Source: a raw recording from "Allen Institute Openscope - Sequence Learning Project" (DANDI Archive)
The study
Head-fixed mice on a running wheel passively watch three 2 s natural movie clips (A, B, C; greyscale footage of mice) while four visual cortical areas are imaged by two-photon microscopy, before, during and after training on the fixed sequence A-B-C. It asks whether cortical neurons come to predict a learned sequence, and whether this is common to several areas.

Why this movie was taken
One of many recordings, not chosen for its content. It has clips and grey screen in random order, with no earlier training session on record. Awake male mouse 684475, 101 days old (Cux2-CreERT2;Camk2a-tTA;Ai93), primary visual cortex, 275 µm deep, 25 min into the session. GCaMP6f in upper-layer excitatory neurons brightens when a cell fires. Left: fluorescence. Right: same field as dF/F over each pixel's median in this clip, 0% black to 83% white. Speckle is noise. 142 frames, about 0.42 s apart, each averaging 4 raw frames; 1.21 µm per pixel; motion-corrected, smoothed. Onsets (s): A -1.2, 12.8, 14.8, 18.8, 20.8, 24.8, 34.8, 50.9, 58.9; B 10.8, 26.8, 28.8, 38.8-48.9 (six in a row), 52.9, 54.9, 56.9; C 0.8, 4.8, 6.8, 8.8, 22.8, 30.8, 32.8; grey 2.8, 16.8, 36.8. Running: 3 s means 21-51 cm/s.

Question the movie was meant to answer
Which cells change brightness, when, and is there any relation to the clips, grey screen or running?

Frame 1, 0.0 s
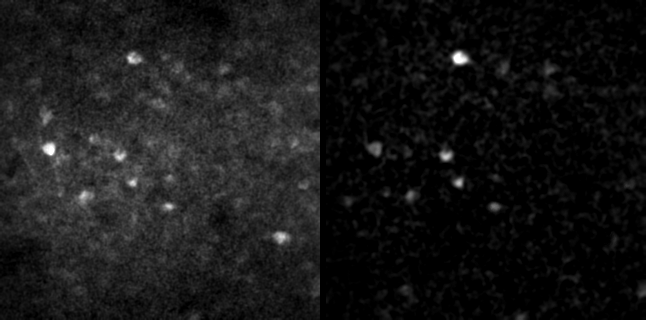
The system is a patch of layer 2/3 to upper layer 4 in primary visual cortex of an awake mouse, about 0.4 mm across. Its excitatory neurons receive visual drive from the thalamus and neighbouring cells, shaped by local inhibition, feedback from higher areas and arousal and running signals. When one spikes, calcium enters and GCaMP6f brightens, then fades over several hundred milliseconds, so each frame reports recent firing. Single spikes are often missed: in this mouse line only about 40% were detected even with close-up imaging [PMC8060029]. V1 responses to natural movies are typically sparse, each cell preferring particular features at particular moments. With no earlier training session on record and clips in random order, this recording probes responses to the clips, grey screen and running before the sequence could be learned.

Clip A has been on for 1.2 s and the mouse is running. Few neurons are active: one soma is at or beyond 83% above its median, and a loose group of about five is raised more moderately, while most of the tissue stays near baseline. Resting brightness is no guide to firing: one bright soma, far from that group, is almost absent in dF/F, so it is at its usual level. The active cells could be driven by clip A, running or spontaneous input; one frame cannot tell.

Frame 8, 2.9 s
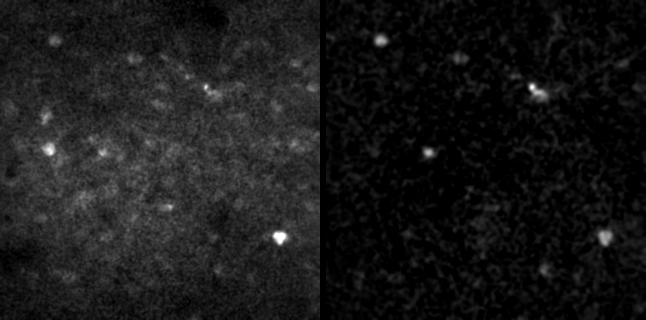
Activity passes from one small set of neurons to another, as expected of sparse coding in which each cell fires briefly. Most of the earlier group was already fading at 0.4 s, before clip A ended, just as a new soma to one side jumped. The strongest soma stayed beyond 83% above median until then and sank close to baseline by about 2 s, consistent with firing stopping and calcium being cleared. One lower member of the group did not fade but peaked again at 1.3 s, 0.5 s into clip C, so it fired anew.

During clip C, few cells fire at once: another soma peaks at 1.7 s, and a third jumps at 2.5 s and is already fading by 2.9 s. By then the persistently bright soma is clearly above its own median, so it is firing more than usual. A different soma also lights up, with a bright spot beside it and a thin, beaded process leading away, probably a neurite, though whether it belongs to that soma is uncertain.

Grey began only about 0.1 s earlier, so these last rises could reflect late clip C, its offset or spontaneous firing. Running continues, so it cannot by itself explain which cells take turns; clip tuning needs repeats.

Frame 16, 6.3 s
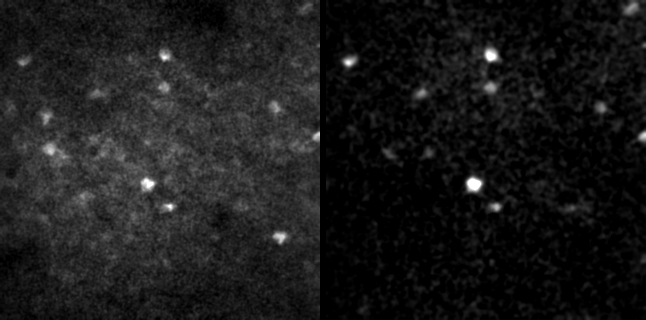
The local network falls nearly silent, then recruits a new set of neurons. During grey screen, the neurons active at 2.9 s fade, and a few others fire weakly or briefly; the strongest of these peaks at 4.2 s and is down to about a third of that by 5.0 s. The persistently bright soma also sinks back to its own median over about 3 s, so its extra firing has ended.

Clip C returned at 4.8 s. At 5.0 s almost no cell responds, but two somata rise by 5.5 s and one of them peaks at 5.9 s. By 6.3 s that one is fading while two others, barely up at 5.9 s, reach about 83% above median and several more join. This staggered order suggests drive from successive features of the clip rather than a shared onset response. Most were not up in grey, but one had also fired at 3.4 s, so it is not specific to clip C. The mouse ran throughout, so running alone does not explain the lull, though spontaneous bursts could still mimic this pattern.

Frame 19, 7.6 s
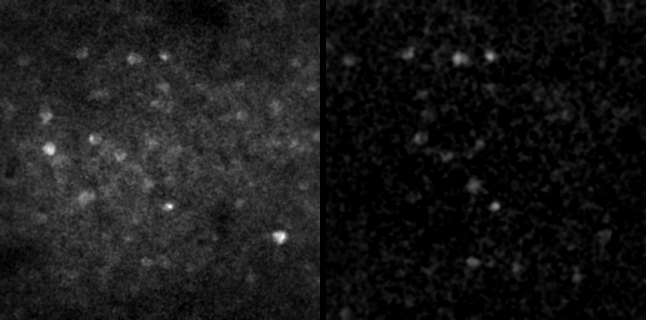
Most of the neurons recruited late in clip C stop firing, and the clip's immediate restart at 6.8 s does not produce a strong shared onset response. The strongest soma drops from beyond 83% above median at 6.3 s to faintly raised by 7.6 s, a gradual decline consistent with calcium clearing after a burst. Two others are brightest at 6.7 s, so they probably fired a little later. One is nearly gone by 7.6 s and the other is still moderately up.

Meanwhile other cells become weakly active. Two somata near the upper group rise by 7.6 s, one faintly up already at 6.7 s, before the restart, so it was not triggered by it. A small central cluster is strongest at 7.1 s and already fading. These modest signals probably reflect few spikes.

The mouse keeps running, so running alone does not explain the turnover. The late clip C cells have not yet reached the phase at which they fired. If features of the clip drive them, they should return around 8.0–8.5 s.

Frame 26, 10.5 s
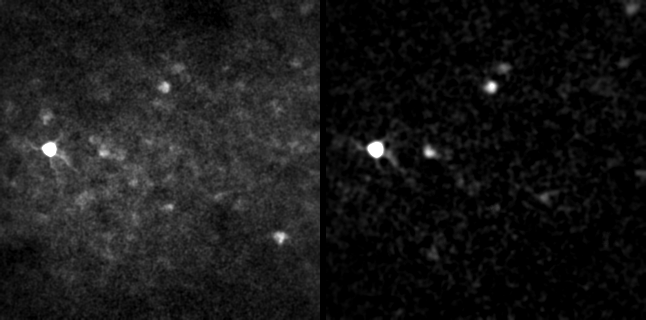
One neuron now dominates as the rest of the network goes quiet. The upper somata fade by 8.0 s while this cell starts to rise, and by 8.4 s it exceeds 83% above median with several dendrites lit, most simply a strong burst. Its spikes probably back-propagate and open dendritic calcium channels. The dendrites lose most of their signal by 8.8 s and all of it by 9.7 s while the soma stays bright, consistent with thin processes clearing calcium faster. They brighten again at 10.1 and 10.5 s, so the cell probably fired a second burst.

Both bursts appear roughly 1.2–1.6 s into successive clip C showings, which hints at a preferred feature, though two passes could coincide by chance. The late clip C group did not return together around 8.0–8.5 s, weakening my prediction; adaptation or variable responses could explain this. Instead, around the 8.8 s restart, one soma is already strong at 8.8 s and about four others come up by 9.2 s. Most fade by 10.1 s, but one stays bright at 10.5 s, when another soma joins. The one that stays had also fired late in clip C at 6.7 s, so a single member of that group may have returned. Running continues, so it does not explain this timing.

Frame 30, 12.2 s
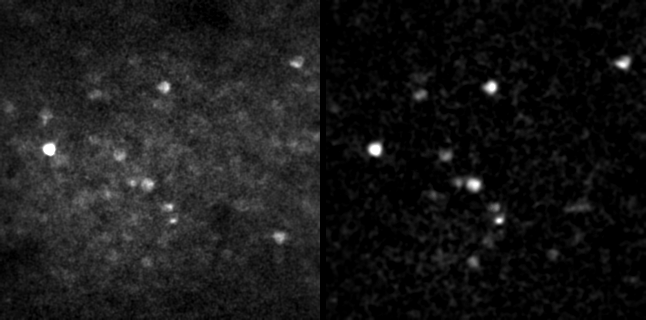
Clip B's first showing in this movie coincides with a staggered relay of firing. At 10.9 s, about 0.1 s after onset, one central soma has jumped as its neighbour from 10.5 s fades, and two others start to rise. One of that pair passes 83% above median by 11.3 s, when a further soma lights up, only to fade by 11.8 s. A smaller spot beside it, perhaps a soma's edge or a dendrite, then takes over.

These cells form a rough line, but activity crossing about 120 µm in over a second is far slower than known cortical waves, and a distant soma joins at 11.8 s. Successive clip features are a likelier cause, though the earliest risers could be carryover from clip C. An upper soma dips, then recovers at 11.8 s, so it fired again.

The dominant neuron loses its dendritic signal by 10.9 s and shows no clear new burst, weakly supporting its clip C preference. Running continues throughout, so it does not explain this order.

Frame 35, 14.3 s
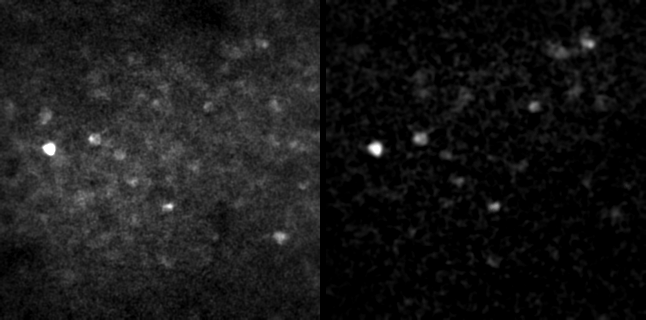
The network passes from clip B to clip A through continued turnover, with no shared response at the change. The upper and far somata lit at 12.2 s fade by 12.6 s, while a lower soma jumps. At 13.0 s, about 0.2 s after clip A began, two more appear. One is nearly gone by 13.4 s, consistent with a brief discharge, but late clip B could equally have driven it. A central soma, dim at first, then strengthens until 13.9 s and fades. By 14.3 s, 1.5 s into clip A, at least three scattered somata rise, so later clip features may recruit them. If so, they should return near 16.3 s.

One soma, probably the dominant neuron, remains beyond 83% above median throughout. GCaMP6f decay alone should not sustain that for 2 s, so it is probably still firing. This weakens my earlier reading that it prefers clip C. Running continues and does not explain the order.

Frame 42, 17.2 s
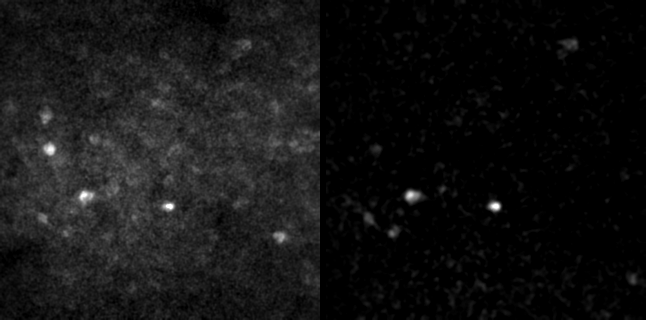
Part of the late clip A response repeats, tentative support for visual drive. At 16.4 s, near the phase reached at 14.3 s, the pair of upper somata, a soma between them and the centre, and a small lower-central cell are up again, though some only weakly. The repeat is incomplete: the strongest late responders, the dominant neuron's neighbour and a far soma that jumped at 14.7 s, had mostly faded by 16.0 s and showed no comparable second peak. Adaptation or varying cortical state could explain that, and with only two showings chance is not excluded.

The dominant neuron declines through the second showing without a clear new burst, so its earlier firing in clip A was not reliably repeated. The lower soma that peaked at 13.9 s, 1.1 s into the first showing, does repeat: it strengthens again by 16.0 s, 1.2 s into the second, and stays bright into grey, probably through continued firing.

About 0.4 s into grey, most clip-driven cells are quiet, but one soma jumps and two neighbours rise weakly. This could be an offset response, late clip A drive or spontaneous firing. Running continues, so it does not explain which cells change.

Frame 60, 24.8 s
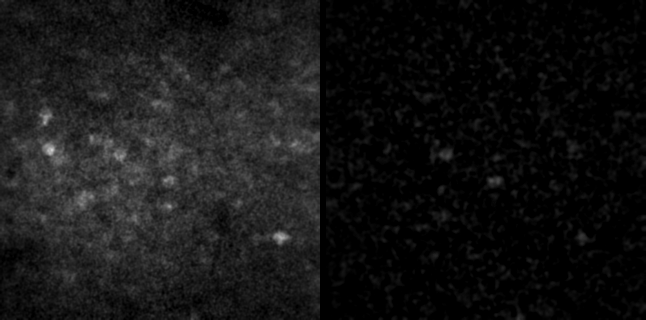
Firing keeps moving between small sets of neurons through grey, two clip A showings and clip C, but some cells recur. A soma near the far edge jumps at 19.3 s, 0.5 s into clip A, and rises again, more weakly, at 21.4 s, 0.6 s into the next. I will call it the early-A soma, although it was silent at that phase in the two showings before grey.

The lower soma that stayed bright into grey fades by 18.5 s, nears 83% above median again at 19.3 s, is dim at 21.0 s and peaks once more at 23.1 s, just after clip C begins. It is therefore not specific to clip A, and may be excitable or broadly tuned. The soma that jumped in grey is still raised at 18.5 s and nearly gone by 19.8 s, more consistent with sustained or repeated firing than a brief offset response; it fires again at 22.7 s.

At 22.3 s, 1.5 s into clip A, several upper somata rise weakly. One of them also rose at 14.3–14.7 and 20.2–20.6 s, always late in A. A lower-central soma is bright then and remains so into clip C, and two other patches appear by 23.5 s.

By 24.8 s almost everything is quiet. Two weakly raised somata are too early to reflect the clip A just starting, so late clip C or spontaneous firing is likelier. Running continues and does not explain the lull.

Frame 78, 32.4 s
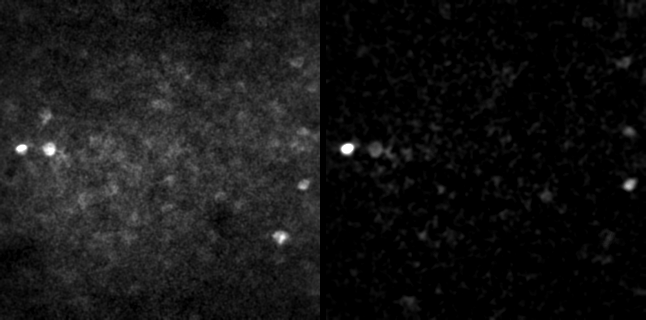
The clips keep recruiting different small sets, and a few cells return at the phase where they fired before. Early in clip A, the early-A soma is up at 25.2 s, 0.4 s in, though weakly, and a central soma peaks at 25.6 s. The lower soma that fired through earlier A showings then jumps at 26.9 s, within about 0.1 s of clip B's onset, and stays bright until 28.2 s. That leaves little time for a response to B, so late clip A or its own excitability is likelier.

Late in B, at 28.2–28.6 s, about eight scattered somata are raised. The early-A soma is among them, so it is not exclusive to A. Most are down by 29.8 s, and at 30.3 s, 1.5 s into the second B, a small adjacent group is up instead, so that response is not repeated. A far soma and a lower-central one do rise at the end of both showings.

Clip C begins quietly: 0.3 s in, a resting-bright soma rises modestly. Another neuron jumps at 31.5 s and is past 83% by 32.4 s. Beside it, the neuron that dominated at 8.4 s is modestly raised, 1.6 s into C, which fits its earlier clip C phase. The far soma peaks at 31.9 s, but its rise began late in B, so it is not specific to C. Running continues and does not explain this turnover.

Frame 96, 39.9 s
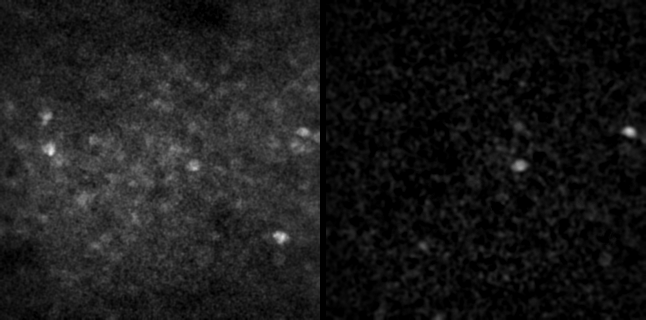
Clip A recruits cells at phases where they fired before, then firing nearly stops on grey screen. The early-A soma goes from near baseline at 34.9 s to beyond 83% above median at 35.3 s, 0.5 s into clip A, with a thin process lit beside it. This is its fourth A showing in a row, and the showings are seconds apart, so visual drive is likely. The upper soma seen late in earlier A showings is also up at 36.1–36.6 s, 1.3–1.8 s in.

Other cells are less tied to one clip. A central soma peaks at 33.2 s in clip C, dims, and peaks again at 35.7 s, 0.9 s into A, close to its phase at 25.6 s. A soma nearer the dominant neuron peaks at 34.9 s, too early to credit to A. The cell that jumped at 31.5 s is only faint by 34.9 s, so it did not repeat its burst in the second C, but the dominant neuron rises modestly at 34.5 s, 1.7 s in.

The clip A cells are mostly gone 0.6 s into grey, and almost none are active by 38.7 s. This second such lull fits loss of visual drive; the mouse runs throughout, so running alone does not sustain firing.

At 39.9 s, 1.1 s into clip B, two widely separated somata are up, unlike the adjacent group at nearly the same phase at 29.8 s. The diffuse background also rises slightly, possibly neuropil activity or an imaging shift.

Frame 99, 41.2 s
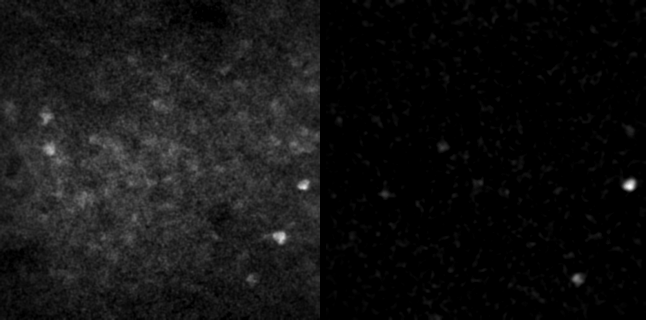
Late clip B passes firing to a new small set of neurons, and the clip's restart at 40.8 s produces no strong shared response. The central soma stays up through 40.3 s, when a neighbour briefly joins it. By 40.8 s both are almost gone, a fast fall that suggests few spikes and quick calcium clearing. The upper far soma dips, partly recovers, then fades, so it may have fired a second time.

A different far soma goes from undetectable at 40.3 s to about 80% above median at 40.8 s and stays high at 41.2 s, most simply a strong burst. It began too early to be a response to the restart. It also rose at the ends of the B showings at 28.6 and 30.7 s, which favours late clip B over spontaneous firing. Another soma appears by 41.2 s, 0.4 s into the new showing. The lower soma that was strong at 27.3 s stays silent, as expected if clip B did not drive that burst.

The raised diffuse background has subsided. Running continues. If clip B drives these cells, the central soma should return around 42 s and the far one near 42.8 s.

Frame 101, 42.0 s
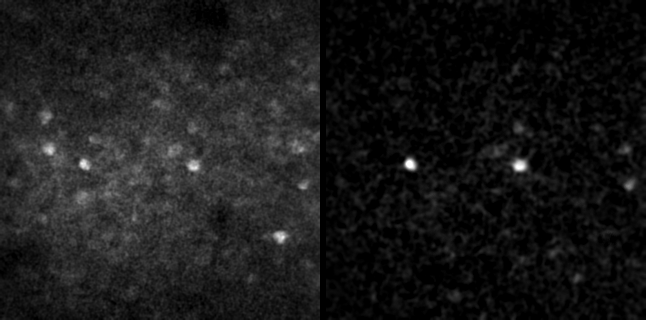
Clip B's second consecutive showing coincides with firing in two new somata, and the central one appears at the phase I predicted. That cell goes from undetectable at 41.6 s to beyond 83% above median at 42.0 s, 1.2 s into the clip. If it is the central soma seen at 39.9 s, this supports drive by a recurring clip feature, although one repeat could be chance. The other, toward the opposite side from the far soma, appears at 41.6 s and brightens further, so it probably kept firing. It was not among the main responders at this phase of the first showing, so the repeat is partial.

The far soma fades over about 0.4 s and then levels off, while the lower one is almost gone, consistent with calcium clearing. A resting-bright soma rises briefly at 41.6 s.

The diffuse background is up again, as at 39.9 s, which makes clip-locked neuropil activity a little more plausible, though a small imaging shift could also do this. Running continues throughout.

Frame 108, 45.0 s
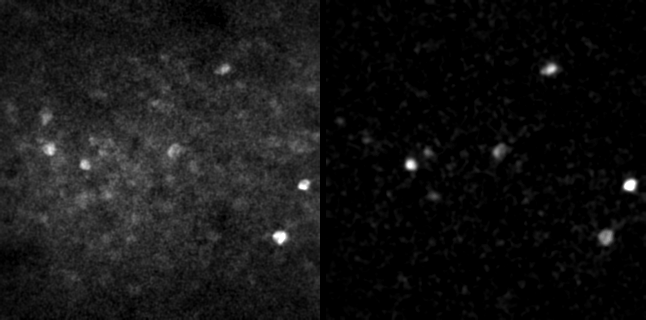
Repeating clip B strengthens the case for visual drive, because several neurons return near the phase at which they fired before. The far soma strengthens at 42.9 s, as predicted, dims, then rises again at 44.6 s and exceeds 83% above median by 45.0 s. With its burst at 40.8 s, that makes three more rises around the end of the clip. The latest began before the 44.8 s restart, so late clip features probably drive it. The lower-central soma seen at the end of B at 30.7 s is up at 42.5–42.9 s and, weakly, at 44.6 s, when an upper soma that was faint at 40.8 s becomes strong.

The soma on the opposite side is less regular. It fades, then rises sharply by 43.3 s, 0.5 s into the third showing and earlier than its first rise at 0.8 s, and it stays bright through 45.0 s. It may be in a longer spell of firing rather than following one clip moment.

The repeat is still partial. The central soma is absent at 44.1 s, weakening its clip-locked reading, while a resting-bright neighbour rises modestly, and other lower cells recruited late in the second showing do not return strongly. Adaptation or cortical state may decide who responds. Continuous running does not explain the timing.

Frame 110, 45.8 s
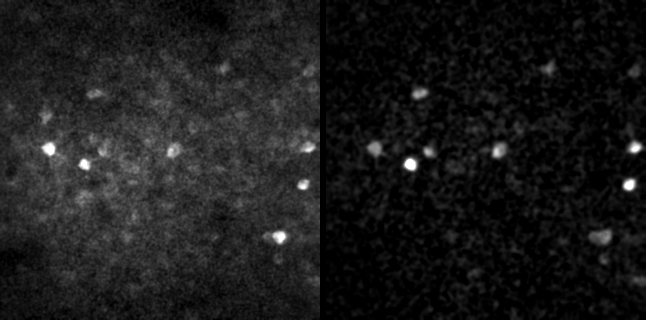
About 1 s into clip B's fourth showing, firing spreads to a wider set of neurons while two strong responders persist. At 45.8 s a soma near the upper group and another at the far edge appear within one frame interval, the latter nearing 83% above median. A central soma, raised at 45.0 s and almost gone at 45.4 s, rises again, so it probably fired twice; its early rise argues against a single preferred phase. Two other somata rise with it. One is the neuron that dominated at 8.4 s, so that cell can also fire in clip B.

The strong soma on the side away from the far edge dips slightly at 45.0 s, peaks by 45.4 s and stays up. It has been bright since 43.3 s, so this looks more like sustained firing than a clean return at one clip moment. The upper soma from 45.0 s fades, consistent with calcium clearing.

The diffuse background rises as it did about 1.1 s into earlier showings, which favours clip-locked neuropil activity, though an imaging shift is not excluded. Continuous running does not explain this timing.

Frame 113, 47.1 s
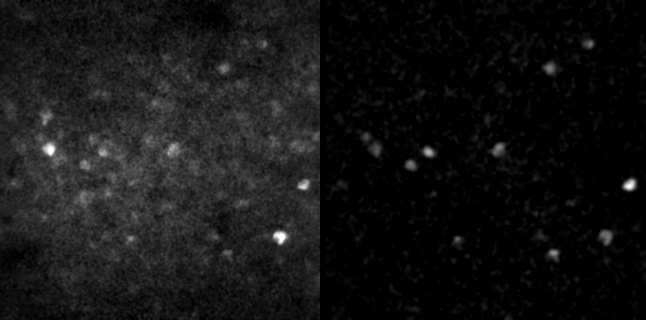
Late in clip B's fourth showing, firing passes to new neurons as the mid-clip responders wind down. The central soma and a second cell peak at 46.2 s, and a cell below the lower resting-bright soma flares then and is nearly gone within a second. By 46.7 s, 1.9 s in, a lower-central and an upper soma strengthen. Both appear to be the cells seen at 44.6 s, so both repeat about 2 s later. The lower-central one was also up at 42.5–42.9 s and at the end of B at 30.7 s, well before this run of repeats, so the end of the clip probably drives it.

The far soma stays strong throughout, dipping slightly at 46.2 s. GCaMP6f decay alone is unlikely to sustain this, so it is probably still firing, which makes its end-of-clip timing less sharp. The strong soma on the opposite side fades steadily, consistent with calcium clearing, while the far-edge cell is nearly gone by 46.7 s.

The 46.8 s restart again brings no strong shared response: two small cells appear by 47.1 s as most others dim. The diffuse background also subsides, continuing its clip-paced pattern. The mouse is still running.

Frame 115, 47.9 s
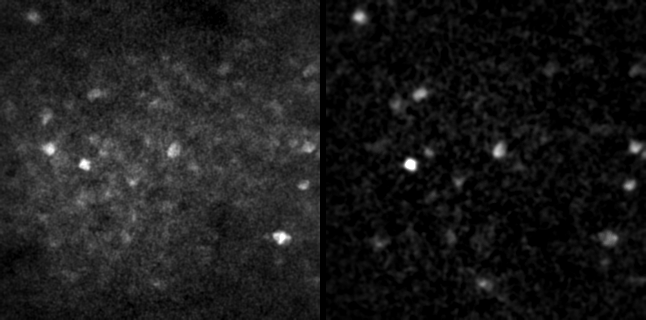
About 1.1 s into clip B's fifth consecutive showing, firing spreads again at the phase where it spread in the fourth, which strengthens the case for recurring visual drive. The central soma is bright at 47.9 s, 1.1 s in, as it was at 45.8 s, 1.0 s in. In between it only decays: its signal at 47.1 s is what remains of the 46.2 s peak and is nearly gone by 47.5 s. Its early rise at 45.0 s therefore has no counterpart here, and a mid-clip moment is the simpler reading.

A soma away from the far edge climbs past 83% above median by 47.9 s after dimming at 47.1 s. It is probably the one that was bright from 43.3 to 46.2 s. A far-edge soma also builds from 47.5 s, probably repeating 45.8 s.

Other somata, one in a far corner, rise within one frame interval, while the late-clip far soma and upper cells fade, consistent with calcium clearing.

The diffuse background returns on schedule, although clip-locked screen light or a small focal shift could mimic neuropil activity. The mouse is still running.

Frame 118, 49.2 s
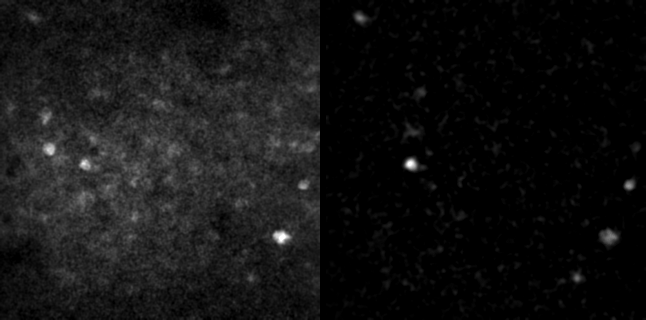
Firing thins out toward the end of clip B's fifth showing, and the restart near 48.8 s again brings no strong shared response. The central soma fades steadily from 47.9 s and is gone by 49.2 s. The soma on the side away from the far edge instead stays beyond 83% above median through 48.3 s and declines only slowly, so it probably kept firing beyond its mid-clip moment.

At 48.3 s a soma near that cell appears, and a small soma pressed against the persistently bright one jumps past 83%. The first is nearly gone within a second, consistent with few spikes, while the second falls back more gradually. At 48.8 s the lower-central soma is weakly up, as is an upper soma that had also been raised at 46.7 s. Late-clip features probably recruited them again, though the lower-central one less strongly, while the upper soma that was strongest at 46.7 s does not return.

A far-side soma persists without the steep end-of-clip rise seen at 40.8 s, so such rises are not reliable. The diffuse background drops by 49.2 s, continuing its clip-paced pattern. The mouse is still running.

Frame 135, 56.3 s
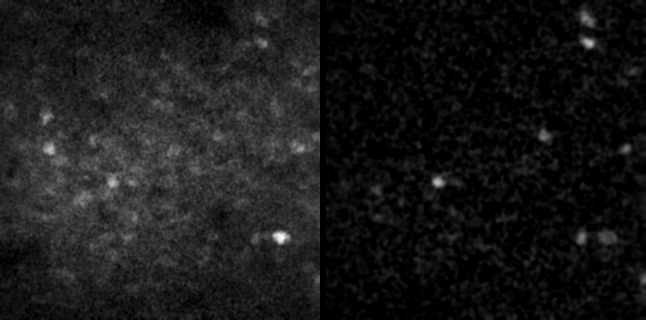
The sixth consecutive clip B ends with a broad, staggered recruitment of neurons. By 50.0 s a low soma and several others are up, and at 50.4 s, 1.5 s into the clip, about eight are raised besides the strong soma that recurred through the B run, several in a loose central band. Most are down by 51.7 s.

Clip A then brings back two earlier responders. The early-A soma is strong at 51.3 s, 0.4 s in, its fifth A showing in a row, and the upper soma seen late in earlier A showings peaks at 52.5 s, 1.6 s in. These returns come about 15 s after the last A, which an intrinsic 2 s rhythm would not explain. The strong soma dims by 51.7 s, its signal spreading sideways, probably from an adjacent cell, and fires again at 52.1 s, so it is not tied to B.

With clip B back, the strong soma is only weak at 53.8 s and absent at 56.3 s, and the band is also missing at 56.3 s, 1.4 s in. Yet the low soma repeats at 54.2 s, 1.3 s in, and a soma last strong at 30.3 s, 1.5 s into B, is up at 56.3 s. Adaptation or shifting cortical state could explain who fails.

An upper far soma is raised in every B frame from 50.4 s, so it has no clear phase. Its neighbour at 53.0 s rose too early for B, suggesting late A drive. The diffuse background is again higher mid-B, and the persistently bright soma does not dim in step with it, which gives no support to a focal shift. Running continues.

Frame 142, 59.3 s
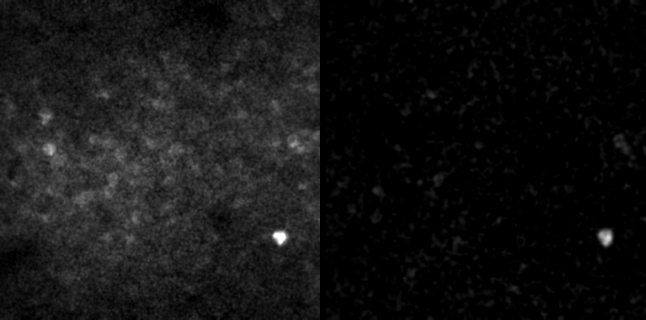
Visual drive by clip B gains support, as several neurons fire again about 2 s after their last response. The soma on the side away from the far edge that was bright at 56.3 s is gone by 56.7 s, then strong at 58.0–58.4 s, 1.1–1.5 s into the next B. Two somata near the far edge and a faint cell beside the persistently bright one also return. The lower-central soma, strong at 56.7 s, is nearly gone by 57.2 s and comes back more weakly at 58.8 s, both in the last 0.2 s of B. It is probably the cell seen at the end of B as far back as 12.6 s, now the most dependable responder in the field.

Two central neighbours join mid-clip, so the broad recruitment of 50.4 s may partly recur. The upper far soma almost disappears by 58.0 s, ending its steady activity.

The decline begins before clip A starts, and 0.4 s into A only the persistently bright soma is strong, probably firing, though a focal shift could contribute. The early-A soma is at most faintly raised, so its response can also fail. Continuous running does not explain this timing.

